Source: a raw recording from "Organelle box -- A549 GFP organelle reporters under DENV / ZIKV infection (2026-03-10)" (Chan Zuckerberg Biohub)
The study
Live A549 human lung adenocarcinoma cells, each well carrying one GFP-tagged organelle marker (NPM1, H2BC21, ACTB, SLC3A2 or G3BP1), were imaged in 3D every 6 h on a spinning-disk confocal, in two uninfected wells and in wells infected with Dengue or Zika virus. No virus dose is given.

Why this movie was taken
It is one field of an uninfected control well (B5), part of a systematic collection that allows comparison with infected wells carrying the same marker; it was not chosen for any event. Left panel: GFP-tagged G3BP1, a marker for stress granules, as a maximum projection that may not span the full cell depth, shown reduced in size with gamma 0.7 and fixed contrast; the brightest parts can saturate. Right panel: label-free phase of the same field, one plane, reconstructed from brightfield. Scale 0.353 µm per pixel. There are only 4 frames, at 0, 6, 12 and 18 h after the first; cells can move, divide or detach unseen between them. There is no correction for bleaching, drift or focus, and fields of one well may overlap.

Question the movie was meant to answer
Without virus, how are G3BP1-GFP signal, cell shape and cell number arranged in this field, and do they change over 18 h?

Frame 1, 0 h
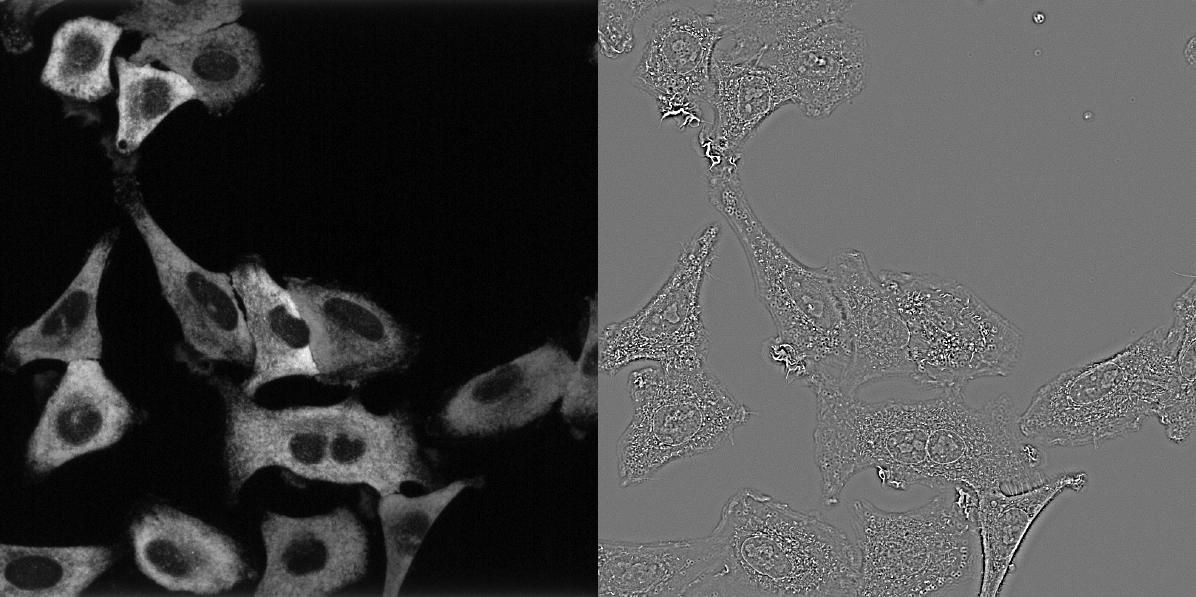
These A549 lung epithelial cancer cells carry GFP on G3BP1, an RNA-binding protein that normally circulates through the cytosol. From other work, when stress stalls translation initiation and ribosomes run off, the exposed mRNA binds G3BP1 and cross-links it into stress granules; dengue and Zika viruses are known to interfere with this response (PMC6613768). This uninfected well shows how the protein, cell shape and cell number behave without virus.

The cells are in an unstressed-looking state: G3BP1 fills the cytoplasm almost evenly, is largely kept out of the nuclei (about a fifth of the cytoplasmic level), and forms no obvious bright granules. The fine mottling probably reflects organelles and vesicles excluding the protein, as the round void at the tip of the triangular upper cell does. Faint specks in the thin process below it are much dimmer than typical granules. Cells differ in brightness, through expression level, thickness or both; the bright band beside one central nucleus may be thick or overlapping cytoplasm.

Fifteen cells show a nucleus and about three more are fragments cut off by the field edge. They sit in loose groups on roughly a third of the substrate. They are spread and polarized, some with long tapered processes, and phase shows folded, ruffle-like membrane at several margins. One cell appears to hold two nuclei, perhaps from failed cytokinesis or a recent division. No cell is rounded for mitosis.

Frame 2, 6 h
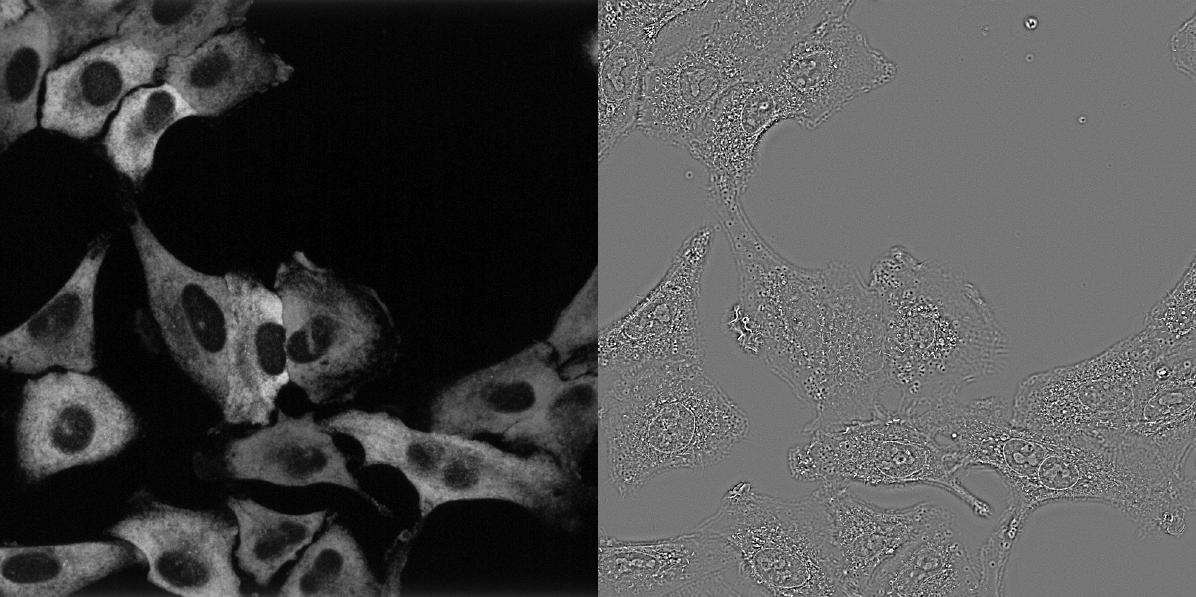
The cells remain in an unstressed-looking state while they migrate and rearrange: G3BP1 is still spread through the cytoplasm, and the few faint specks are too small and dim to call stress granules.

The binucleate cell has migrated about 40 µm, roughly 7 µm/h, and kept both nuclei in one cytoplasm, which makes a stable binucleate state likelier than an unfinished division. A dimmer cell now lies behind it, trailing a thin tail back toward it. This is possibly the spindle-shaped cell from below, similar in brightness, having slipped past its neighbour, with the tail being rear adhesions slow to release. But a thin process also remains near the spindle's old place, running from under the binucleate cell to the field edge, so the spindle may instead have left that way. The outer central cell has spread a broad, ruffled lamella facing open substrate, and its nucleus, smooth at 0 h, now looks deeply folded, with a strip of G3BP1 probably marking cytoplasm in the cleft.

Eighteen cells now show a nucleus, against fifteen. Cells have come in at the upper edge of the field, and two smaller cells at the bottom replace one larger cell, probably an unseen division, though immigration is possible.

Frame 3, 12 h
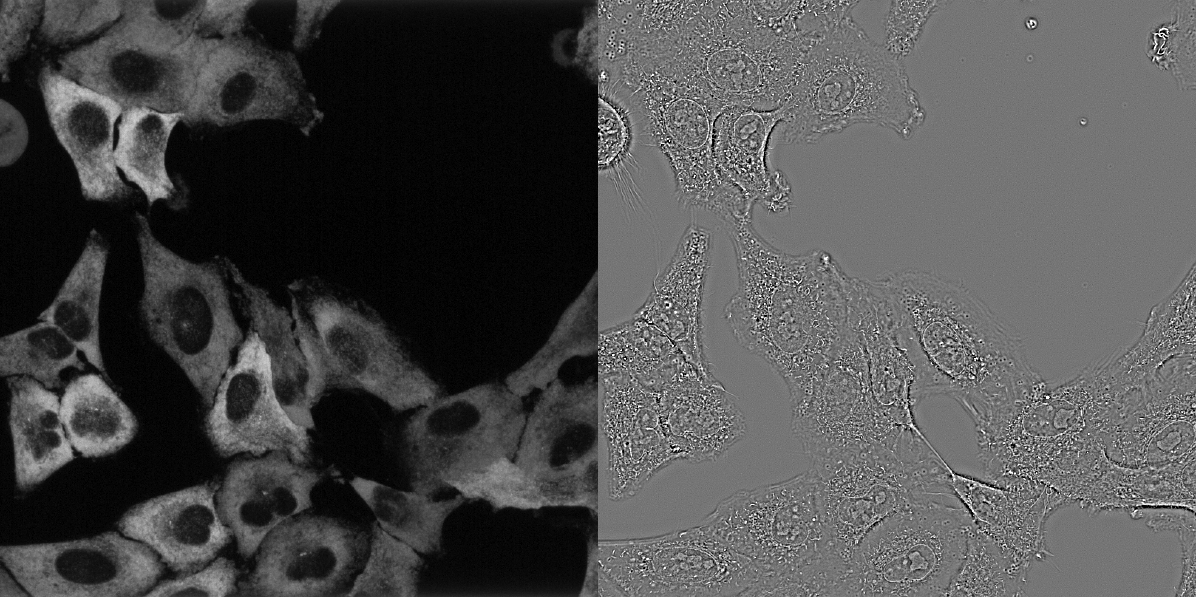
The population is proliferating while its G3BP1 stays dispersed. At the field edge one cell has rounded up, still anchored by radiating retraction fibres, and G3BP1 fills it without a clear nuclear void, broken only by a thin dark streak that is probably the chromosomes. This is probably mitosis, with the nuclear envelope broken down. Near it, two single cells have each been replaced by a similarly bright pair, most likely daughters of unseen divisions: each new nucleus covers about 115–130 µm², against about 195 µm² in the single cells at 6 h. One of these daughters has a lobed nucleus. About twenty-three cells now show a nucleus (or are in mitosis), through division plus immigration.

In the centre, the bright cell has contracted from a broad band into a compact wedge. Where the outer cell lay there are now two cells. One still carries the outer cell's dense vesicles and a single nucleus, so it is probably the same cell with its nucleus unfolded. The other is thin, dim and poor in vesicles, and a taut fibre runs from its base to a small cell below. It is probably the dim migrating cell of 6 h, which has gone from its old place, now squeezed in beside the outer cell with its tail stretched behind, although an unseen division could also have supplied it. The binucleate cell can no longer be identified with confidence; a bright, streaked sheet beyond its last position may be part of it.

Small specks, often just one beside a nucleus, remain, but no cell shows convincing stress granules. Some dimmer cells have dimmed further while the bright ones hold their level, so spreading or altered expression explains this better than uniform bleaching.

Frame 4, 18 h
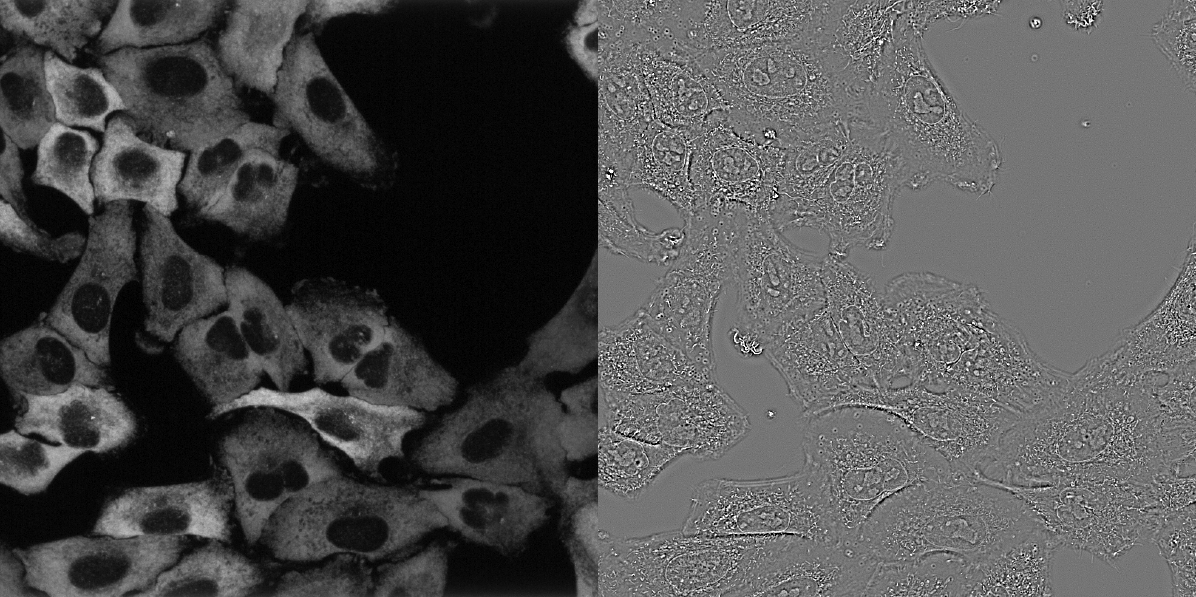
The population keeps proliferating and filling in, still without a stress response. About thirty-two cells now show a nucleus, and some forty are present if edge fragments are included, from division and probably immigration; cells cover about 60% of the substrate. Two bright cells in the upper group have become three of the same brightness, so one has probably divided. Where one cell stood at the edge of that group, two overlapping cells with lobed nuclei now sit close together, and the centre has new adjacent pairs, probably daughters of unseen divisions. The large tapered cell beside them, with a nucleus of about 270 µm² at 12 h, has given way to a smaller cell with one of about 170 µm², again suggesting division. The rounded cell at the field edge is gone and flattened cells occupy the area, consistent with completed mitosis, though its daughters cannot be traced.

Cells are also spreading into gaps: one of the dim pair now reaches the upper group, while the bright central wedge has probably become the long spindle, its nucleus some 30 µm further on and a tapered tail trailing back to where the wedge was. A lower cell still shows two apparent nuclei.

G3BP1 remains diffuse and cytoplasmic, with only isolated specks, mostly near or over nuclei. Neighbours still differ strongly in brightness, so expression probably varies between lineages. Growth and crowding over 18 h do not visibly trigger stress granules here.

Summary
G3BP1 is a soluble cytoplasmic RNA-binding protein. From other work, it condenses with untranslated mRNA into stress granules when translation initiation stalls (PMC10830107). In these uninfected A549 cells it stayed dispersed in the cytoplasm and largely outside interphase nuclei at all four times, so the cells kept an unstressed-looking state while they moved and multiplied.

At 0 h fifteen cells with visible nuclei sat, spread and polarized, in loose groups. By 6 h neighbours had rearranged, a binucleate cell had migrated about 40 µm with both nuclei still together, and the count was eighteen. By 12 h two single cells had been replaced by pairs with nuclei about 40% smaller, probably daughters, and a rounded cell with retraction fibres and G3BP1 throughout was probably in mitosis. The count was then about twenty-three. By 18 h that rounded cell was gone, probably after dividing, two bright upper cells had become three, and about thirty-two cells with nuclei, some forty with edge fragments, had joined into more continuous groups. Open substrate still remained on one side of the field.

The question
The movie answers this partly. All four frames show diffuse, cytoplasmic G3BP1 with only isolated faint specks and no convincing stress granules. Specks did not become denser over time, whereas a dengue and a Zika field shown at the same contrast held many bright G3BP1 puncta by 18 h, so such puncta would have been seen here. Brief granules could still come and go between frames. Brightness differs strongly between cells throughout. The typical cytoplasmic signal fell about 12% over 18 h, but traced bright cells and their probable daughters held their level, so spreading, expression or a changing mix of cells explains this better than uniform bleaching. Shape changes from loose, tapered cells at 0 h to more closely packed, often polygonal cells at 18 h, with some spindles persisting; cover rises from about 34% to 60% of the field. Cell number roughly doubles (0 versus 18 h), but division and immigration cannot be apportioned. One field cannot represent the well.

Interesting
1. Paired or lobed nuclei recur: a binucleate cell at 0 and 6 h, and several cells at 12 and 18 h. They are also common in another field of this well from the start, so this looks like a trait of the line. This could mean failed cytokinesis or missegregation, although overlapping daughters can mimic it. Moderately sure of the nuclear shapes, unsure of the cause. Test with DNA and membrane labels, imaging every 5–10 minutes, and compare with untagged A549, since G3BP1-GFP expression might contribute.

2. Probable sister cells match in brightness: at 12 h a bright cell has become a pair within 5% of each other and its dimmer neighbour an equally matched dim pair, less than half as bright. Inherited protein or stable expression differences could explain this. Fairly sure of the match, less of the lineage. Test by tracking lineages over several divisions. It matters because, in other work, added G3BP1 drives condensation in a concentration-dependent way (PMC10824102).

3. Isolated specks, often one beside a nucleus, are clearest at 12 and 18 h. They could be small condensates, vesicles, autofluorescence or, from their position, something at the centrosome; low confidence. Test by co-staining TIA1, poly(A) RNA and a centrosome marker, adding arsenite or cycloheximide, and imaging untagged cells.

